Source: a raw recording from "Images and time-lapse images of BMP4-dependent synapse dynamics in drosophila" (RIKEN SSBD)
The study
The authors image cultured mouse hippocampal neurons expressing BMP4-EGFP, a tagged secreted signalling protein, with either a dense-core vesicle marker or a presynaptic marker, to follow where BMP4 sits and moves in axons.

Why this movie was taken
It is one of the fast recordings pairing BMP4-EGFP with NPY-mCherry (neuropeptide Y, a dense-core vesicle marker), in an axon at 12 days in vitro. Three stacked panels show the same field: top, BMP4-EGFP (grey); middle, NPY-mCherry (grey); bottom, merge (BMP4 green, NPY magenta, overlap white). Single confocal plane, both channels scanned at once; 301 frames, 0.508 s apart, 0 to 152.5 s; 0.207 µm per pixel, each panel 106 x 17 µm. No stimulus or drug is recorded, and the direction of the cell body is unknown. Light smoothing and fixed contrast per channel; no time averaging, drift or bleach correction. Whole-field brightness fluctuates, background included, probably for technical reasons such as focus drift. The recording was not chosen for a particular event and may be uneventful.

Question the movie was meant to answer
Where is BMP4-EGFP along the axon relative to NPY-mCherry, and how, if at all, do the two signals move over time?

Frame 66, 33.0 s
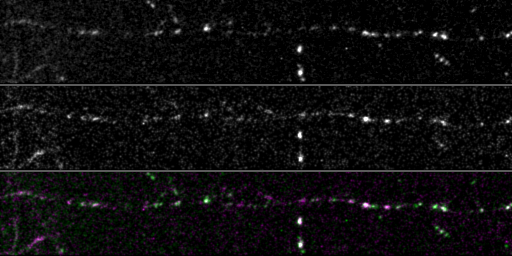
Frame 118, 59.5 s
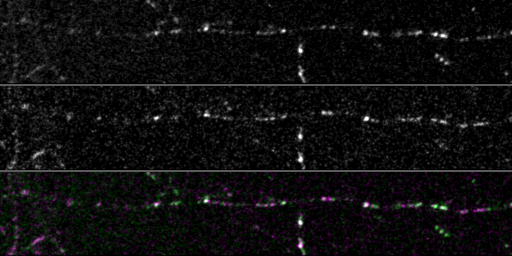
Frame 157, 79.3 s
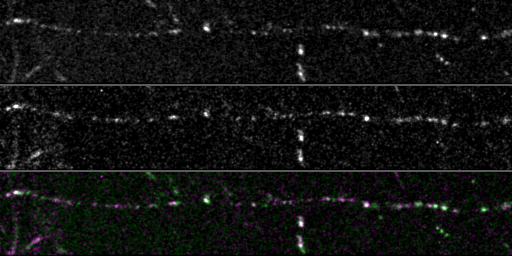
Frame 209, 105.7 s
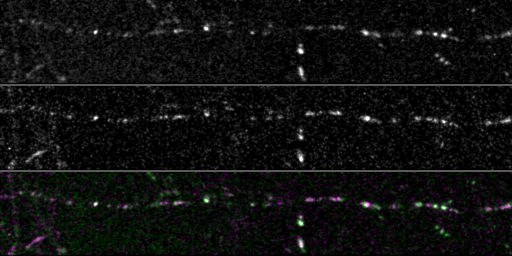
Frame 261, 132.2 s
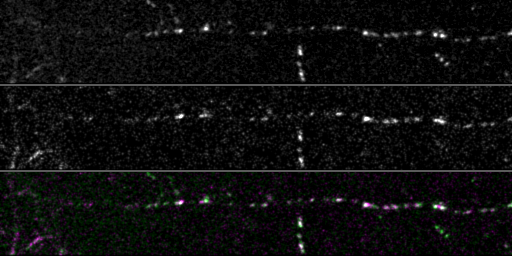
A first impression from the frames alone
NPY-rich cargo parks on a BMP4 store for nearly two minutes and leaves without it. Seen: an NPY-rich spot slides about 2.5 µm into the BMP4-rich end at 24-26 s. NPY there about doubles while BMP4 stays steady. At 141-142 s an NPY-rich spot leaves, NPY at the end falls by about a third, and BMP4 is again unchanged. Inference: the stores sit side by side without mixing, and a site can capture and release one class of cargo while holding another. That the same vesicle stayed throughout is unproven, because other NPY-rich cargo joined.

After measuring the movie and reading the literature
Neuropeptide carrier parks at BMP4 store, then leaves
Once, in one mouse nerve fibre, a bright packet of the neuropeptide marker NPY with almost no visible BMP4 slid onto a stationary BMP4 deposit; NPY stayed high there for about two minutes, and a similarly bright packet then left without a detectable change in the BMP4.

What could not be tested comes first. There was no pH neutralisation, bouton marker, organelle marker or second NPY movie, so what the organelle is, why it stopped and why it left are unknown. This is one event at one site in one axon.

Along the axon most BMP4 sits in fixed deposits while carriers bearing NPY, BMP4 or both run past in both directions. A bright NPY spot waits about 2.5 µm left of a strong BMP4 deposit, then slides onto it at about 24-26 s. NPY there rises by 2.3 to 3.0 units in every window tried, and BMP4 does not step. At about 141 s an NPY-bright spot leaves on the far side. NPY falls by 0.5 to 1.4 units, a step that clears the null in only some windows, and BMP4 again shows no step.

The missing BMP4 step is informative: seven of seven control arrivals or departures by BMP4-loaded carriers show one. Steps below about 1 unit in the wide window, or about 0.5 in the core, would be missed.

Was it the same organelle? The arriving and departing spots have similar NPY brightness, 14.6-16.8 and 16.1 units. Of 15 NPY-bright track segments away from the site, only these two are nearly BMP4-free. Against this, the NPY loss is about half the gain, and another bright carrier reached the site's left flank by about 116 s; it carried BMP4, so it does not match the departing spot. The likeliest account is one organelle making a long stop while some other NPY joined or stayed.

'BMP4-poor' may mean 'BMP4 hidden', since acid quenches EGFP but spares mCherry. Rightward traffic is slower, and if slower means retrograde (PMC9718525) an endosome or amphisome fits. The supporting excess of BMP4-poor carriers going right is fragile (p=0.04 or 0.14), and the overall direction difference is not significant.

The first reader's wider inference, that a site captures one cargo class while holding another, is only partly supported. Two pools coexisted without detectable exchange. But the same spot also parked outside the store for at least 23 s, BMP4-loaded carriers also stop and leave, and the side-by-side offset is within the scatter of other spots.

NPY organelles pausing at synapses is the nearest published result (PMC9718525); amphisomes also stop at boutons (PMC6884526). What is left as new is a single two-colour example. The source paper could not be read.

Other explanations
1) The organelle is an acidic late endosome, amphisome or lysosome with hidden BMP4-EGFP (about 50%; concerns identity, not the stop). For: EGFP is acid-quenched and mCherry is not (established knowledge); strongly BMP4-poor detections selected on NPY are about 13 of 39 rightward against 1 of 17 leftward (Fisher p=0.04), but at a stricter threshold 10 of 35 against 1 of 16 (p=0.14). Against: the overall direction difference is not significant (p=0.08 to 0.31), and other bright rightward carriers keep BMP4.
2) A true NPY-only dense-core vesicle or cluster: about 40%, not separable from rival 1 here.
3) A different NPY carrier left than arrived: about 20%. For: incomplete NPY loss and the 103-116 s carrier. Against: its BMP4 content and the rarity of BMP4-free bright spots.
4) Crossing in projection by another neurite or plane: about 5%; the spot follows this axon's centreline in and out.
5) Focus, drift, bleaching or processing: under 2%.

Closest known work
Nearest: PMC9718525 (opened, find passages). NPY-tagged organelles in mouse thalamocortical axons move both ways and pause 50% more often than chance within 0.5 µm of synapses. Same: NPY carriers stop and leave. Left as new: one two-colour example in which a BMP4 store at the stopping place shows no detectable change; no such second cargo appears in the passages read.
PMC6884526 (opened, find passages): retrograde TrkB amphisomes in rat hippocampal axons stop at boutons, dwell and move on. Differs: markers; not NPY or BMP4.
PMC13202839 (opened, find passages): capture of circulating peptide vesicles in Drosophila clock-neuron terminals. Differs: population level, one cargo class.
PMC12772503 (title and abstract opening only): motors for dense-core vesicle circulation.
PMC6187028 (title and abstract opening only): two to three dense-core vesicles per synapse on average, so separate vesicles at one site are expected.

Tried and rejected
Direction analysis: overlapping detections gave p=1e-12; separated ones gave 0.06 to 0.31, so the difference in BMP4 content by direction is not established.
Departure step: depends on the window (null fraction 0 to 0.13; 0.067 with the wider null).
Projection, averaging, excerpting: single confocal plane, both channels scanned at once, no time averaging, no duplicated frames; the 0.7-px smoothing and fixed contrast cannot create a spot moving in one channel, but clipping compresses NPY and the movie starts with the spot already parked, so its earlier history is unknown. Kymographs average 5 px across the axon, but single frames show both moves.
Sub-pixel side-by-side offset: not trusted beyond suggestion, because other spots differ by similar amounts.
NPY-only handling by the site: not shown.
The last three searches returned nothing because the limit was reached.

